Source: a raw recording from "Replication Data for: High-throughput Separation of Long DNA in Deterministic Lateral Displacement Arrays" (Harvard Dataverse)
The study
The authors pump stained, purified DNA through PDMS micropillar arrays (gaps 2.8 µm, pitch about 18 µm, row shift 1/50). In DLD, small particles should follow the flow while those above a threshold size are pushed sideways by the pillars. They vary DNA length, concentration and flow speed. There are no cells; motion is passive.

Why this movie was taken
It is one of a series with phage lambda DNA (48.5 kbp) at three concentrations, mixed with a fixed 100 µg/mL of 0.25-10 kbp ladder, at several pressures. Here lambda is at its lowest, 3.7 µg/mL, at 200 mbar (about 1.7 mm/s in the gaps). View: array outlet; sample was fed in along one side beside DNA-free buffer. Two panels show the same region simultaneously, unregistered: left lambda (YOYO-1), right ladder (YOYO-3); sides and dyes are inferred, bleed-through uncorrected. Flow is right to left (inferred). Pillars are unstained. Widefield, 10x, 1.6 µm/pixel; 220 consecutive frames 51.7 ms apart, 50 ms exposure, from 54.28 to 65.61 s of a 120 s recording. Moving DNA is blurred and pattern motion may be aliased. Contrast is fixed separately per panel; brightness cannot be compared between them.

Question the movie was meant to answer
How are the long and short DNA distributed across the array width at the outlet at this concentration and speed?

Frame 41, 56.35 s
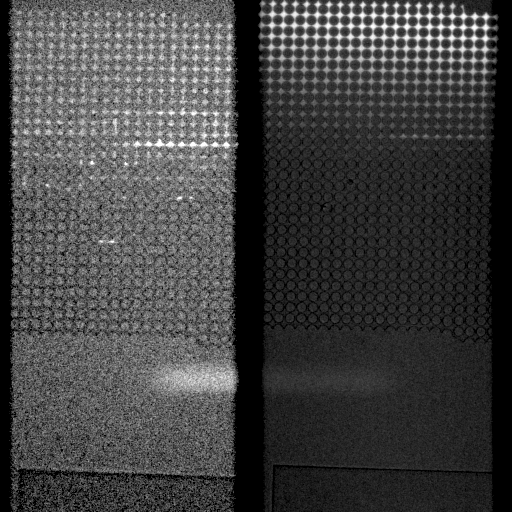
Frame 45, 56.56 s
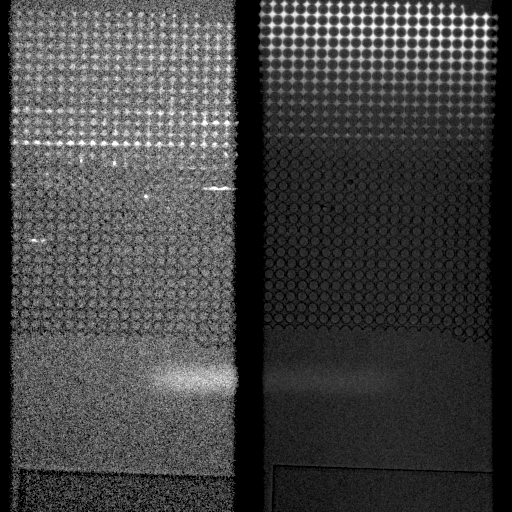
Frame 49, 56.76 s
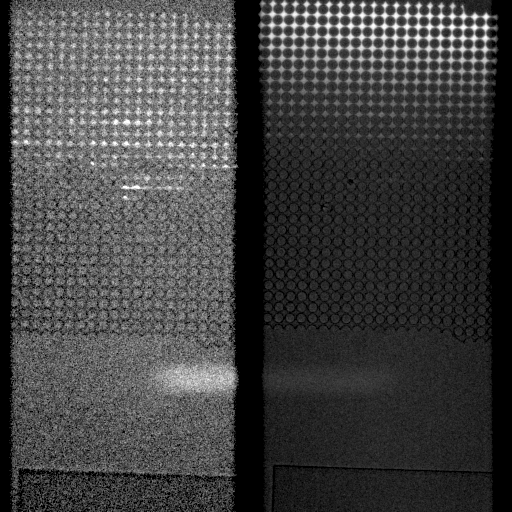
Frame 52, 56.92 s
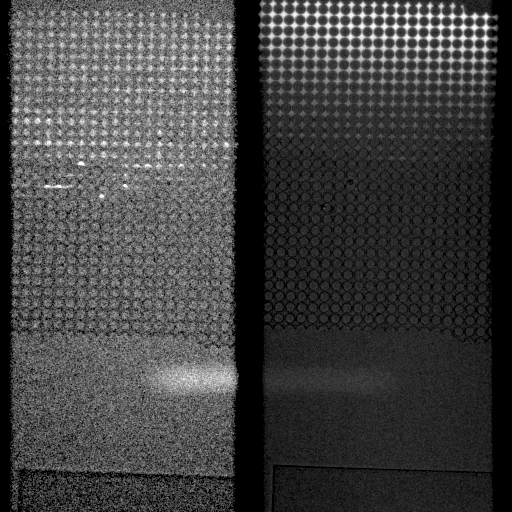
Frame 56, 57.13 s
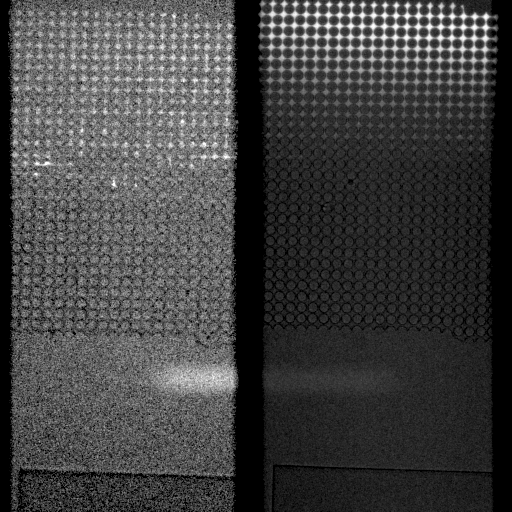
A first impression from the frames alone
Ladder-channel signal travels with lambda bursts more strongly than bleed-through from isolated objects predicts. Seen: a faint ladder-panel line advances with the dense burst at 56.35 s and again with later stretches. By the estimates in the notes it is two to four times stronger, relative to lambda, than in most isolated outer objects. The much brighter streak at 64.26 s gives only a weak ladder-channel line, so it serves as an internal bleed-through reference. Inference: ladder fragments may be carried with lambda in a loose cloud, so that some short DNA is displaced beyond its own threshold, or YOYO dyes may have exchanged between molecules. Co-transport would be a purity limit for the separation that depends on concentration rather than size.

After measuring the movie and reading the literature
Long-DNA bursts carry excess short-DNA-channel light
In one movie, all 39 long-lasting bursts of long DNA counted next to the short-DNA stream had a higher share of short-DNA-channel light than any of 34 objects farther out, so one fixed colour leak does not fit, but whether short DNA travels along or the dyes have swapped is untested.

The device should push 48.5 kbp lambda DNA sideways and leave fragments of 10 kbp or less in the flow. The first reader noticed the short-DNA channel brightening with lambda bursts more than a colour leak should allow.

What would decide the cause could not be run: there are no single-dye controls, covalent labels or sizing of the displaced DNA. The cause is untested.

The excess is there. After undoing the display gamma and registering the panels, lambda appears as bursts in single gap rows, each with a ladder-panel trace at zero lag (r 0.83-0.89 in lanes 132-165). In lanes 121-165, 39 of 39 long bursts have a higher ladder-to-lambda ratio than any of 34 objects in the outer lanes, and this holds at two other thresholds (41 of 41, 29 of 29). Lane ratios are 0.12-0.15 at the ladder's fading edge, 0.096 in lane 165 and about 0.05 farther out. The named burst is about three times the outer level. Matched brightness, removal of saturated pixels and other gammas keep the difference. Lanes fluctuate almost independently.

One of my own tests weakened on rechecking. Compact objects in the burst lanes first looked ladder-poor, but 2 of 7 are burst-like, and at a stricter threshold 4 of 6 are. Position across the array is the robust predictor, object shape is not, and brightness does not predict the ratio at all.

Mixed parcels, with ladder DNA carried by lambda or released with it, fit the spread between bursts and the loss of the excess farther out (45%). The nearly flat ratio where quiet ladder signal falls threefold fits YOYO-3 sitting on lambda itself (35%). YOYO is known to spread slowly between molecules and stain unevenly (PMC3799460). Optical or spectral effects, including objects at different heights merged by widefield imaging, get 15%. Smoothing, gamma and shared exposure blur could not produce a lane-specific ratio.

Repetition is weak. One of four other movies shows strong co-fluctuation with a position-dependent ratio, at 117 ug/mL, so not a dilute replicate; three are uninformative. The claim covers one 11 s excerpt.

The nearest paper is the source itself, PMC9611613. It suggests lambda carries short fragments at high concentration but describes this dilute sample as well separated at this speed. I found no bleed-through correction or event-level ratio in the text read. What remains new is a small event-by-event excess in the dilute sample, with a labelling artefact nearly as likely as co-transport.

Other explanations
1. YOYO-3 exchanged onto lambda, possibly with energy transfer (about 35%). For: flat ratio, exact co-location; YOYO spreads among DNA molecules with time and heat and stains unevenly; ladder is in 27-fold mass excess. Against: outer objects lack the excess unless they are aggregates or differently stained; bursts within a lane vary.

2. Spectral or optical effects: dye-load-dependent emission, different height or focus per channel, residual nonlinearity or lane-dependent response (about 15%). For: no single-dye controls; lane is the robust predictor and object shape only a threshold-sensitive one. Against: the step from 0.096 to 0.049 between adjacent lanes 165 and 176, the ladder-poor object in lane 154, matched brightness, unsaturated bins and gamma tests.

3. One constant bleed-through with background and blur (under 3%). Against: 39 of 39 long bursts above all 34 outer objects.

4. Sideways wobble of the stream or lamp flicker (under 5%). Against: different lanes are nearly uncorrelated (mostly within +/-0.2, extremes -0.19 and 0.26); DNA-free rows have r about 0. Not fully clean: lambda and ladder main lanes share a slow trend (r 0.33-0.36 at lags -10 to 10 frames), compatible with shared supply.

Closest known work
Nearest: PMC9611613 (opened, source). Same device and mixture; proposes that lambda carries short fragments at 117 and 230 ug/mL. Left as new: an event-by-event excess in the dilute sample, cause unproven.
PMC3799460 (opened, passages): YOYO-1 stains heterogeneously and spreads slowly among molecules with time, heat and salt. Supports the dye-exchange rival; one dye, nanochannels.
PMC10603618 (opened, passages): same two dyes and Optosplit in pillar arrays, waves and mixing at 400 ug/mL lambda; no short DNA.
PMC10893274 (opened; word search for YOYO-3, two-colour, short DNA, mixture, ladder found nothing): DNA waves at high concentration.
None of the eight searches returned a report of ladder signal riding on dilute lambda bursts.

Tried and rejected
Rejected: one bleed-through ratio; saturation, gamma and brightness; local background; misregistration; wobble across lanes; lamp flicker. Weakened by rechecking: my same-lane compact-versus-long contrast, which depends on the event threshold; it was defined after seeing the first event list. Not usable as replicates: the four high-concentration movies.

Processing: the stored frames are consecutive, with 0.5 px smoothing, gamma and fixed contrast per panel. Smoothing is the same in both panels and cannot create a lane-specific ratio; gamma and clipping were tested. The 50 ms exposure blurs both panels alike, as they are simultaneous. Widefield projection through the channel depth could hide compact objects and bursts at different heights; not excluded. The excerpt is 11 s of 120 s, so burst frequency and persistence are unknown.

